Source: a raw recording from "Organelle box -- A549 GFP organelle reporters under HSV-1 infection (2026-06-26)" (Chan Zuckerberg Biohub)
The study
Live A549 human lung adenocarcinoma cells, each well carrying one GFP-tagged organelle marker, are left uninfected or given mCherry-tagged herpes simplex virus 1 (HSV-1) at MOI 3 and imaged on a spinning-disk confocal. With this marker there are 32 infected fields (wells B2, C2) and 9 uninfected fields (well A2).

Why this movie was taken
It is one field of a systematic collection, not chosen for what it shows, and may be uneventful. Virus was added at 0 h. Top left: GFP-tagged H2BC21, marking chromatin, as a maximum projection that may not span the whole cell depth. Top right: label-free phase, one plane. Bottom left: the virus's mCherry, which fills infected cells, one plane. Bottom right: Hoechst (DNA), one plane. Seven frames, at 0, 3, 6, 9, 12, 15 and 18 h; 0.352 µm per pixel. Cells can move, divide or detach unseen between frames. Fluorescence is reduced in size and shown at gamma 0.7 with fixed contrast; the brightest parts can saturate. Bleaching, drift and focus are not corrected. Fields of one well may overlap and are not independent replicates.

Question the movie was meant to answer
Do the chromatin marker, DNA stain, viral mCherry signal and cell appearance change over 18 h after virus is added, and if so when and in which cells?

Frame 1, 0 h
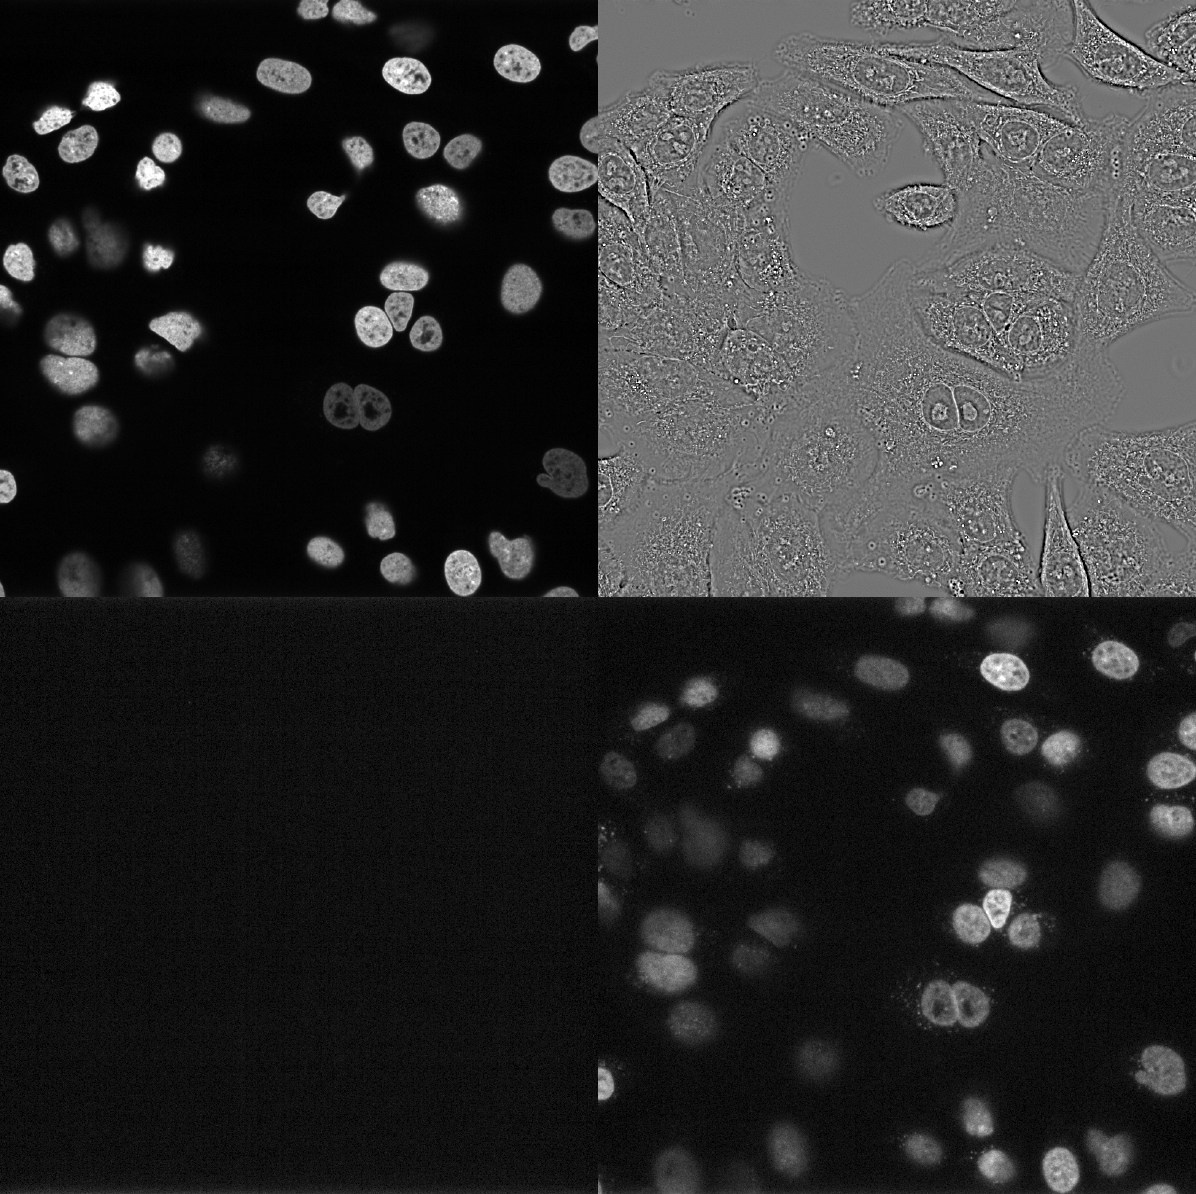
These human lung adenocarcinoma cells package their DNA around histones, and H2BC21-GFP built into nucleosomes reports where that chromatin lies. Hoechst binds DNA directly, so it can also stain viral genomes if enough accumulate. In other work, HSV-1 capsids travel along microtubules to nuclear pores and release their DNA into the nucleus, where expanding replication compartments push host chromatin toward the nuclear edge. The experiment asks whether and when that reorganisation accompanies viral gene expression, reported by mCherry, and damage to the cell.

At the moment of virus addition, the population shows no sign of infection. No cell has mCherry above background, as expected before viral genes can be transcribed and translated. Chromatin fills most nuclei in an interphase texture, interrupted by dark holes that match the nucleoli visible in phase, and Hoechst broadly agrees. The cells are mostly flat and spread in a patchy sheet with open gaps; no clear mitotic figure is visible.

The cells differ before infection takes hold: H2B-GFP varies widely, probably through unequal transgene expression. One large cell appears binucleate, its paired nuclei dim in H2B-GFP yet well stained by Hoechst. Some nuclei are lobed or irregular, so odd shape alone will not indicate infection. Blurred nuclei may simply lie outside the focal range.

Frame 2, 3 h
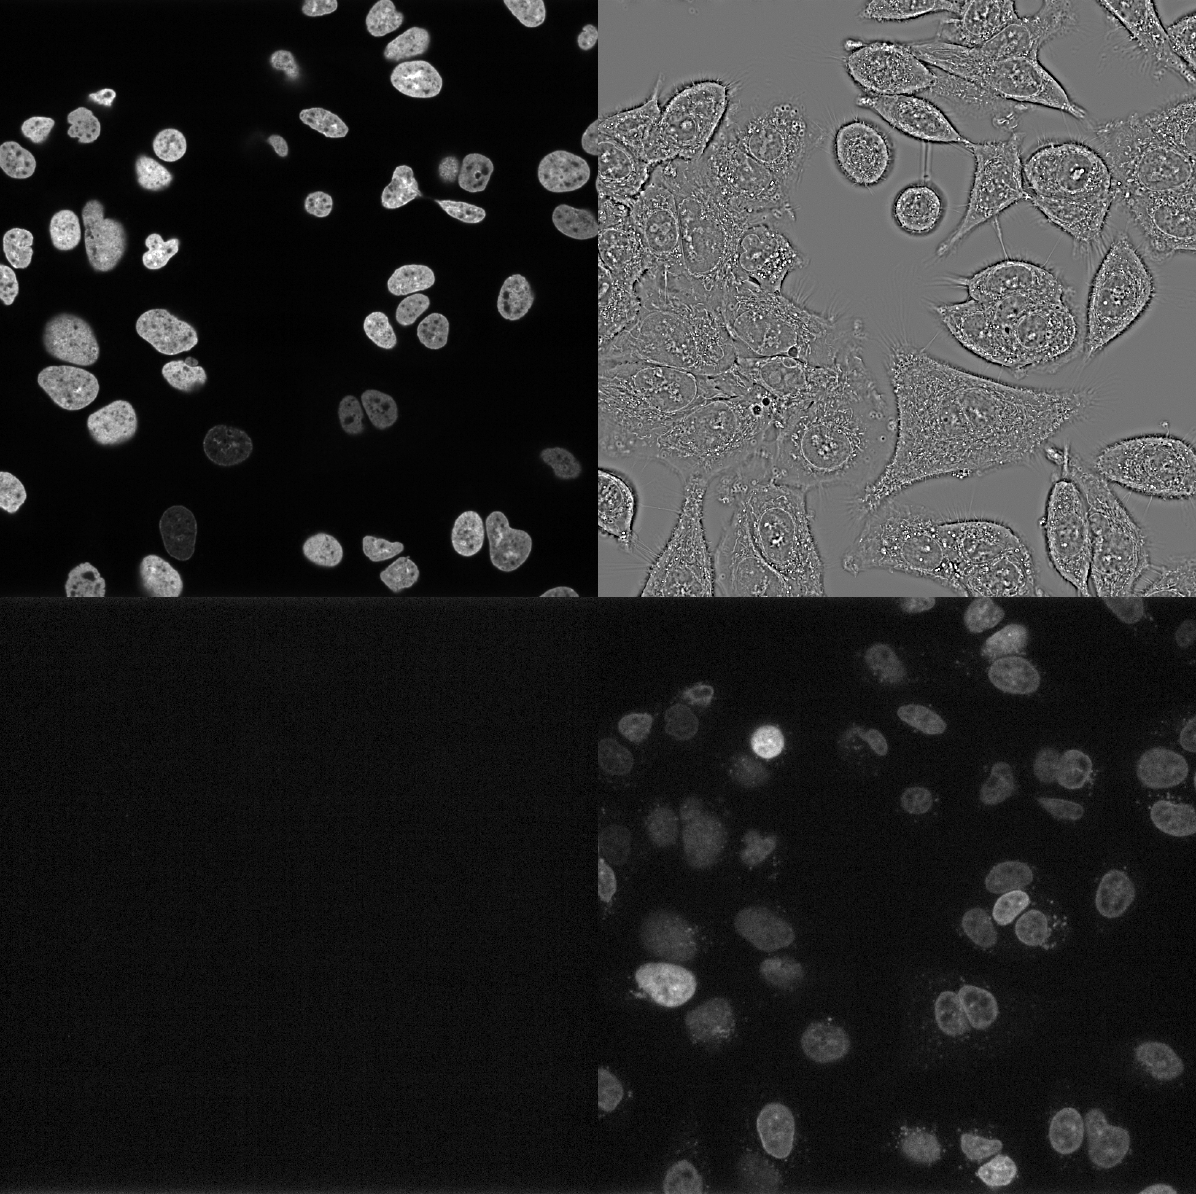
The cells are pulling in their edges before the viral reporter is clearly detectable. Over these three hours the covered area falls from about 88% to 78% of the field: several cells become compact or rounded, with fine fibres at their margins, and the large binucleate cell draws its broad skirt into a smaller, angular outline. Actomyosin contraction with partial loss of adhesion probably drives this. Uninfected fields of the experiment spread over the same interval instead, so imaging or ordinary migration is an unlikely cause; early HSV-1 gene products or another effect of the inoculum fit better. mCherry is at the edge of detection in about three cells, one of them newly rounded, so reporter expression may just be starting.

Chromatin also looks different. The binucleate pair's combined outline shrinks by about a quarter and its large nucleolar holes give way to smaller, scattered ones, while many other nuclei show fine holes and a distinct H2B-GFP or Hoechst rim. This may be early nuclear remodelling, but sharper focus accounts for some of it, and no nucleus has chromatin cleared to its edge as expected around large replication compartments.

Two tapered nuclei share a thin H2B-GFP bridge, probably the tailed pair at 0 h and a leftover of incomplete chromosome separation rather than infection.

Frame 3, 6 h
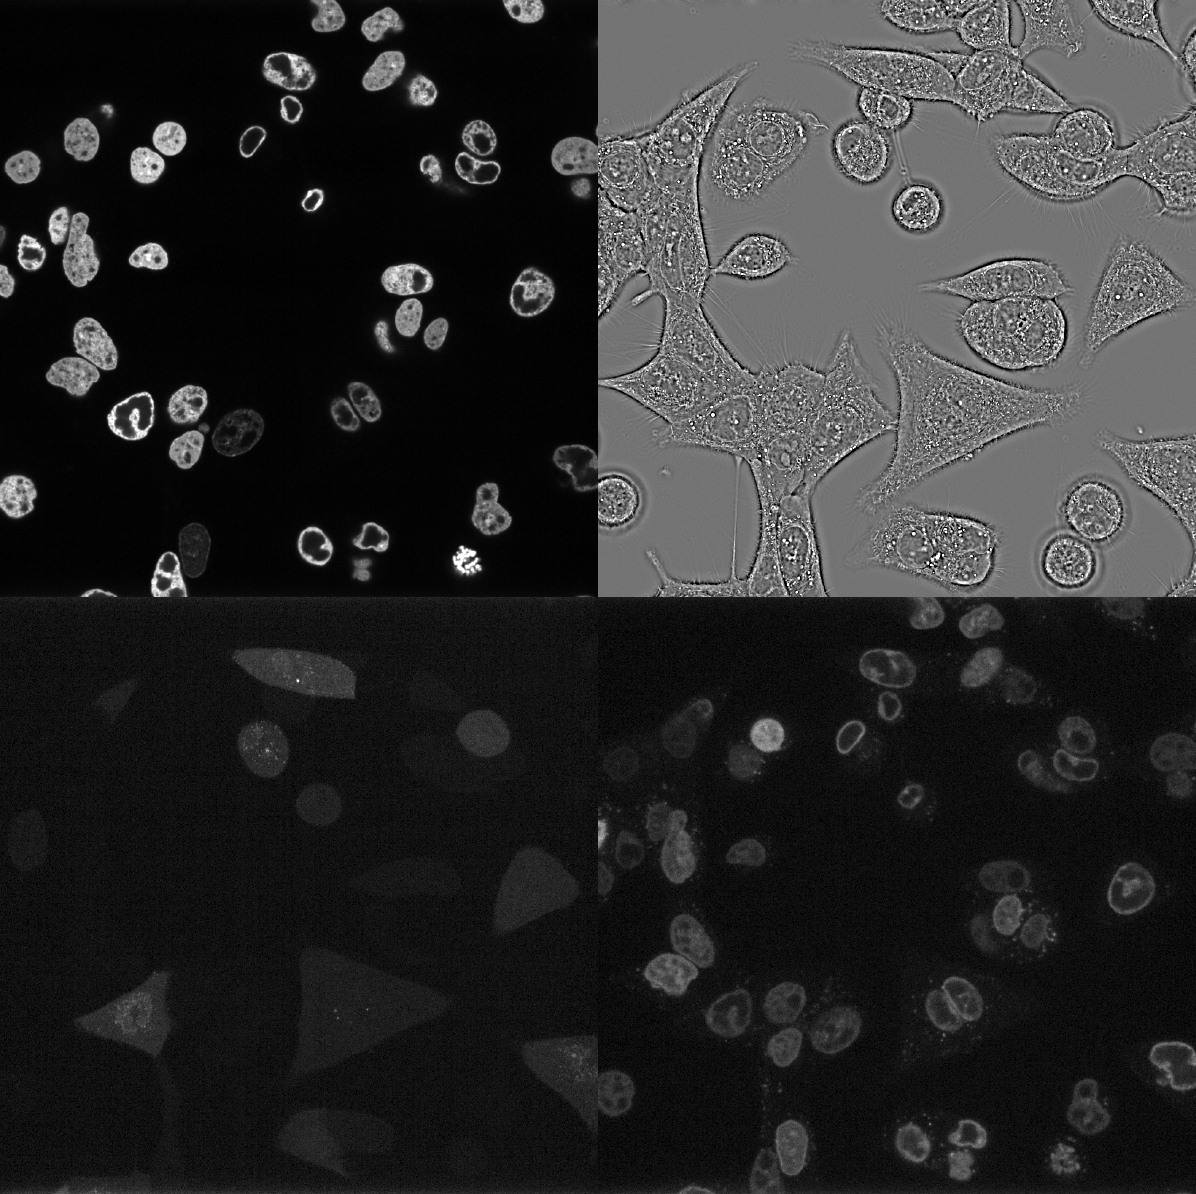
HSV-1 has moved into productive infection in a subset of cells, and their chromatin is being displaced at about the same time as the viral reporter appears. mCherry now fills roughly a dozen cells, unevenly. In many of these, H2B-GFP has collapsed from a full interphase texture into a thin rim, sometimes with a central island that may surround a nucleolus. Replication compartments probably occupy the cleared interior. Hoechst is also depleted there, so viral DNA is not visibly accumulating enough to replace the host stain.

The cells are out of step: the binucleate pair has only partial voids and weak mCherry, while many mCherry-negative nuclei keep filled chromatin. Differences in viral dose or entry time could explain this.

Two cells already rounded at 3 h are now mCherry-positive with ring nuclei, which supports early viral rounding for them. Rounding alone is not diagnostic, though: one rounded, mCherry-negative cell has condensed chromosomes resembling prometaphase, so it has apparently entered mitosis.

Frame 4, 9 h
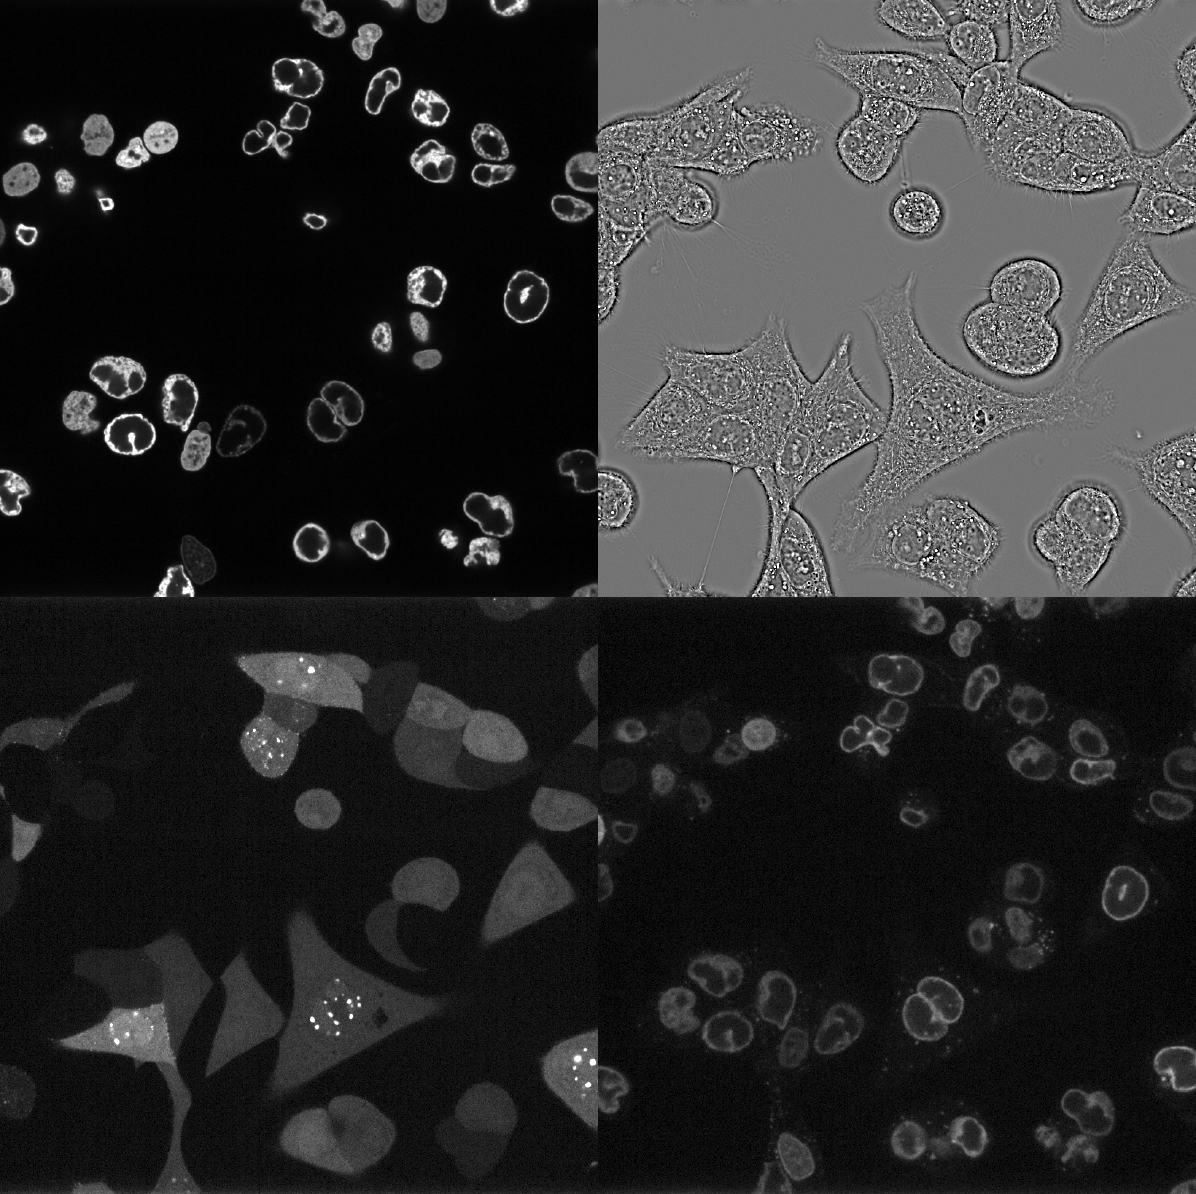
HSV-1 gene expression has spread through much of the population, and nuclear remodelling is catching up in cells that lagged at 6 h. mCherry is brighter and covers about 31% of the field, up from 14%. The binucleate cell's two nuclei have regained about 40% in outline area, back to their size at 0 h, and their partial voids have merged until H2B-GFP is mainly a thin rim. Several filled nuclei nearby now have large cavities, and Hoechst shows similar rims. Expanding replication compartments probably drive this: in other cells, H2B is displaced to the nuclear edge as small compartments coalesce into one (PMC6832731).

mCherry has also gathered into bright spots over the cleared nuclei of the binucleate cell and several others, possibly viral protein assemblies or reporter aggregates.

More cells have rounded and packed together, but neighbours keep sharply different mCherry levels, arguing against widespread fusion. The binucleate cell remains spread, so chromatin clearing does not require rounding.

Where the mitotic cell was, two unequal, irregular H2B-GFP masses lie in a cell body that is no longer spherical and is now weakly mCherry-positive. The cell has apparently left mitosis, but whether it divided evenly, or at all, is unclear. Some weakly mCherry-positive or mCherry-negative cells, mainly in the upper-left group, keep filled nuclei.

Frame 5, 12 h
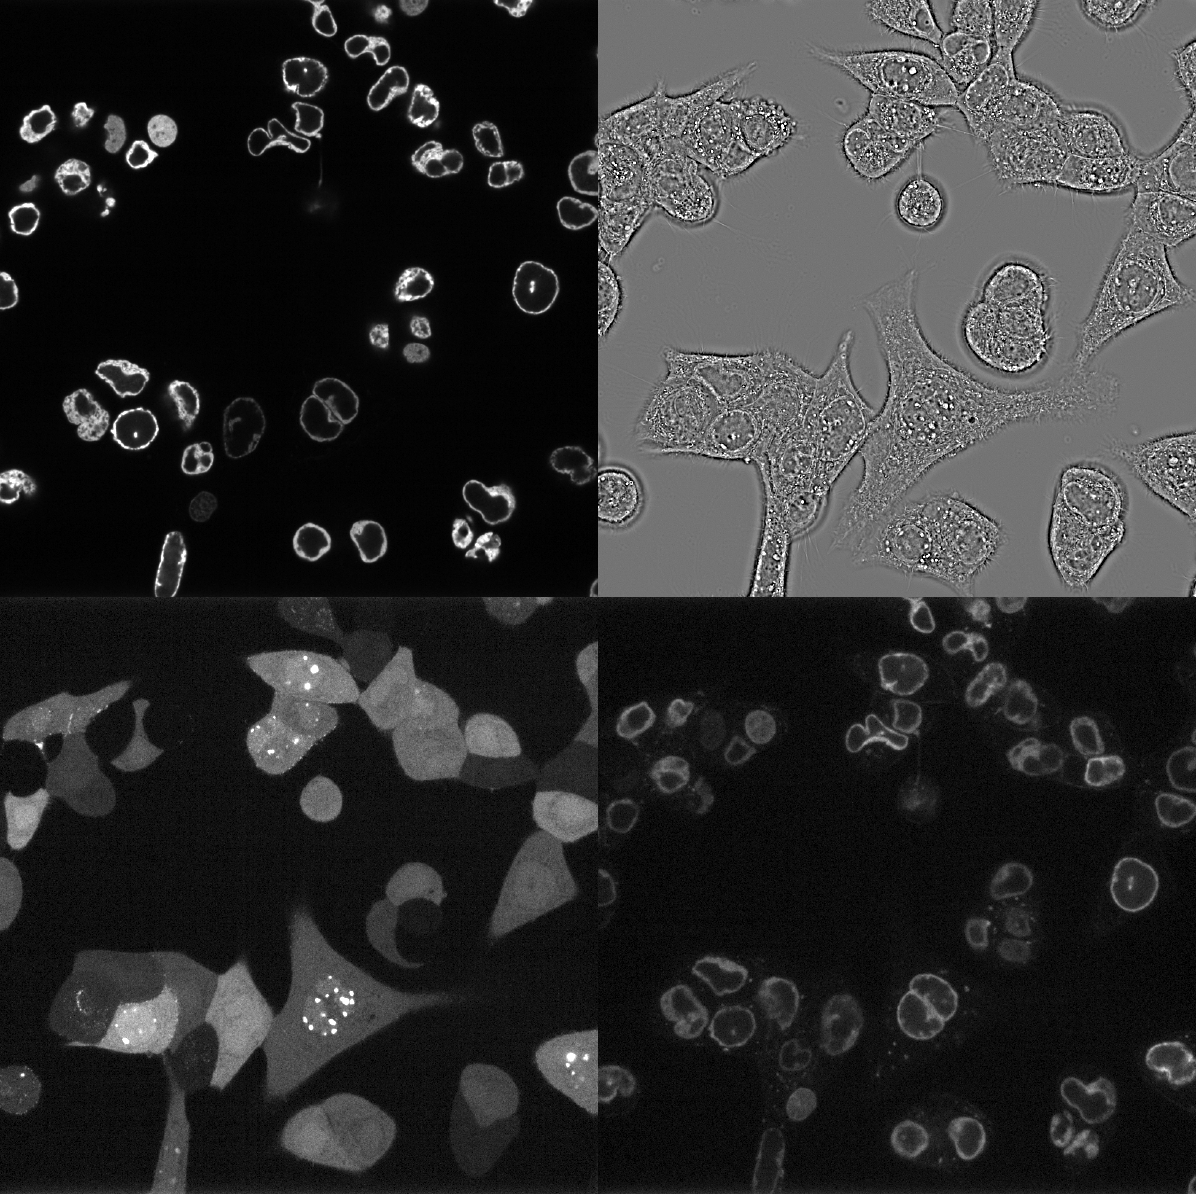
HSV-1 is recruiting lagging cells while infection matures in those infected earlier. In the upper-left group, several formerly dim or negative cells now contain clear mCherry, and some nuclei there have developed cavities. A filled nucleus in the lower-left cluster has also opened into several chambers as its cell acquired weak mCherry. A few nuclei remain filled, including a bright one in the upper-left group. Delayed entry or gene expression could explain these late changes, as could spread from neighbours.

Not every nucleus becomes a smooth shell. In the upper-left group, a small shrunken ring seen at 9 h is now several separate bright pieces in an mCherry-positive cell, which suggests nuclear fragmentation, perhaps apoptotic. The two masses left by the mitotic cell have both developed cavities, so post-mitotic chromatin is probably being cleared too.

In the binucleate cell, the bright mCherry foci over the nuclei cover about twice the area they did at 9 h, while the H2B-GFP rims persist and the cell stays spread. In the lower-left cluster, an arc of puncta lies over a nucleus, along its new cavity; in the upper-left group, rows of puncta follow cell borders. These could be sites of viral assembly or trafficking, or reporter aggregates.

The isolated rounded cell has lost its sharp chromatin ring, leaving diffuse H2B-GFP and Hoechst and a thin strand towards the group above. Its chromatin may be dispersing or being pulled out, although defocus could contribute; retained mCherry argues against gross membrane rupture.

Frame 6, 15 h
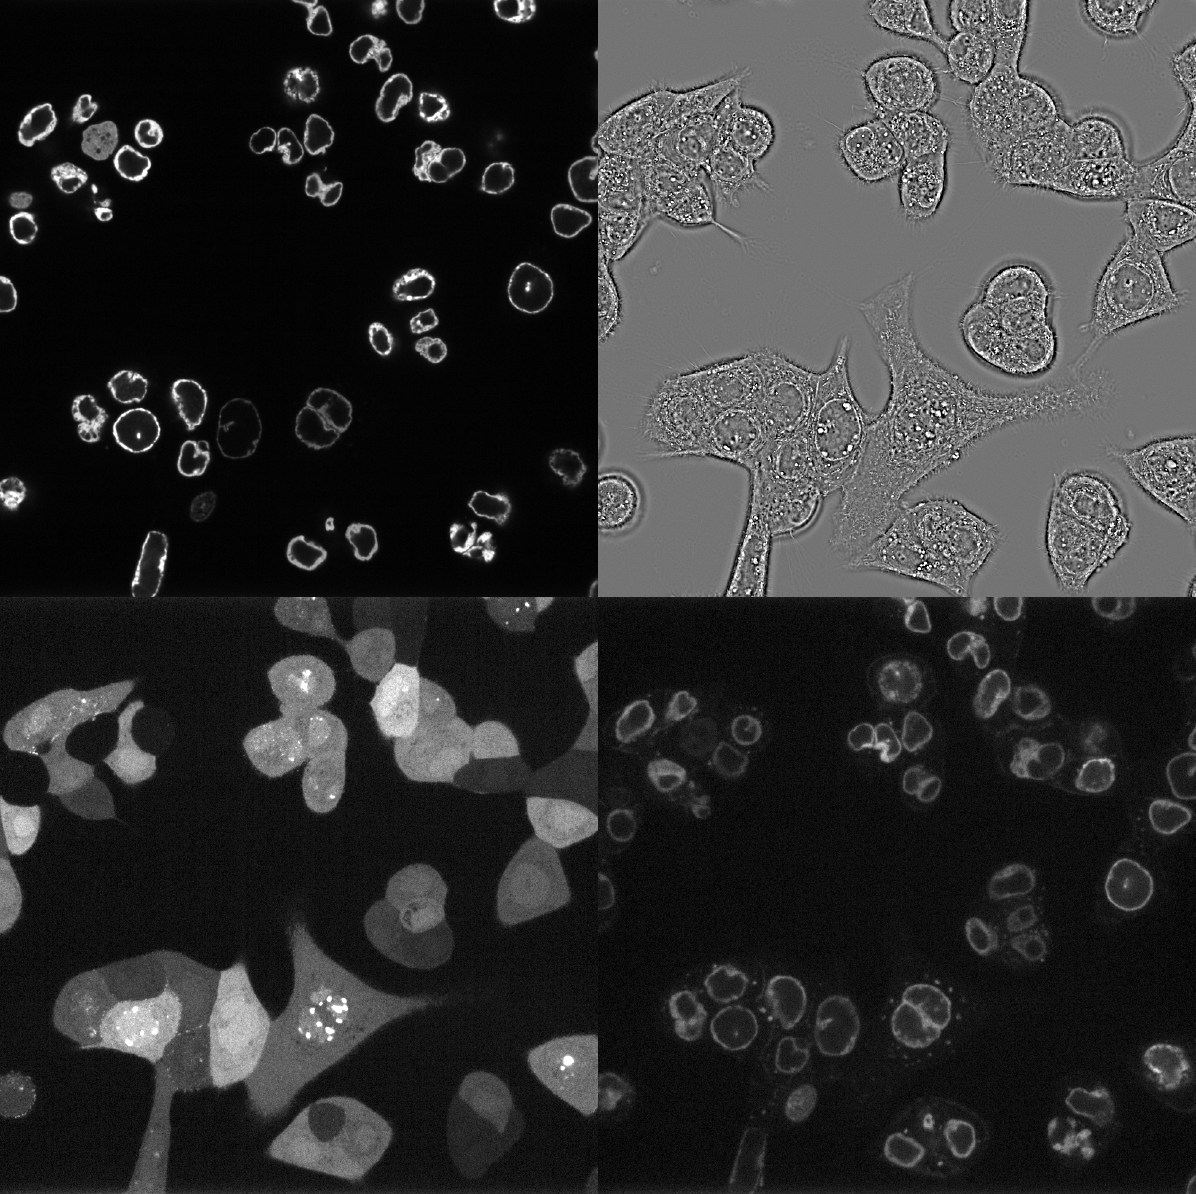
HSV-1 is now remodelling several nuclei that had resisted. In the upper-left group, the bright filled nucleus has opened into a rim with an inner chromatin island, while its cell is still barely mCherry-positive. In the compact cluster beside the binucleate cell, the last filled nucleus is now a ring, and mCherry occupies the former negative gap. Three nearly mCherry-negative cells still keep filled nuclei: two in the upper-left group, one of them large and mottled, and one with dim H2B-GFP but strong Hoechst at the lower edge of the lower-left cluster. The population remains out of step.

Older infections keep maturing. mCherry has risen sharply in one cell of the upper chain. A previously elongated cell has rounded and its mCherry foci have clustered, consistent with late loss of adhesion; its nuclear rim looks broad and ragged in both DNA channels, which may be real disorder or the imaging plane grazing a lifted nucleus. The binucleate cell stays spread, with its foci still expanding over the nuclei. Hoechst puncta around them have been present since 0 h and are no more numerous now, so they are probably dye in vesicles rather than a product of infection.

The isolated rounded cell has apparently joined the group above and shows a sharp two-lobed chromatin rim, so its faint chromatin at 12 h was probably defocus, not dispersal.

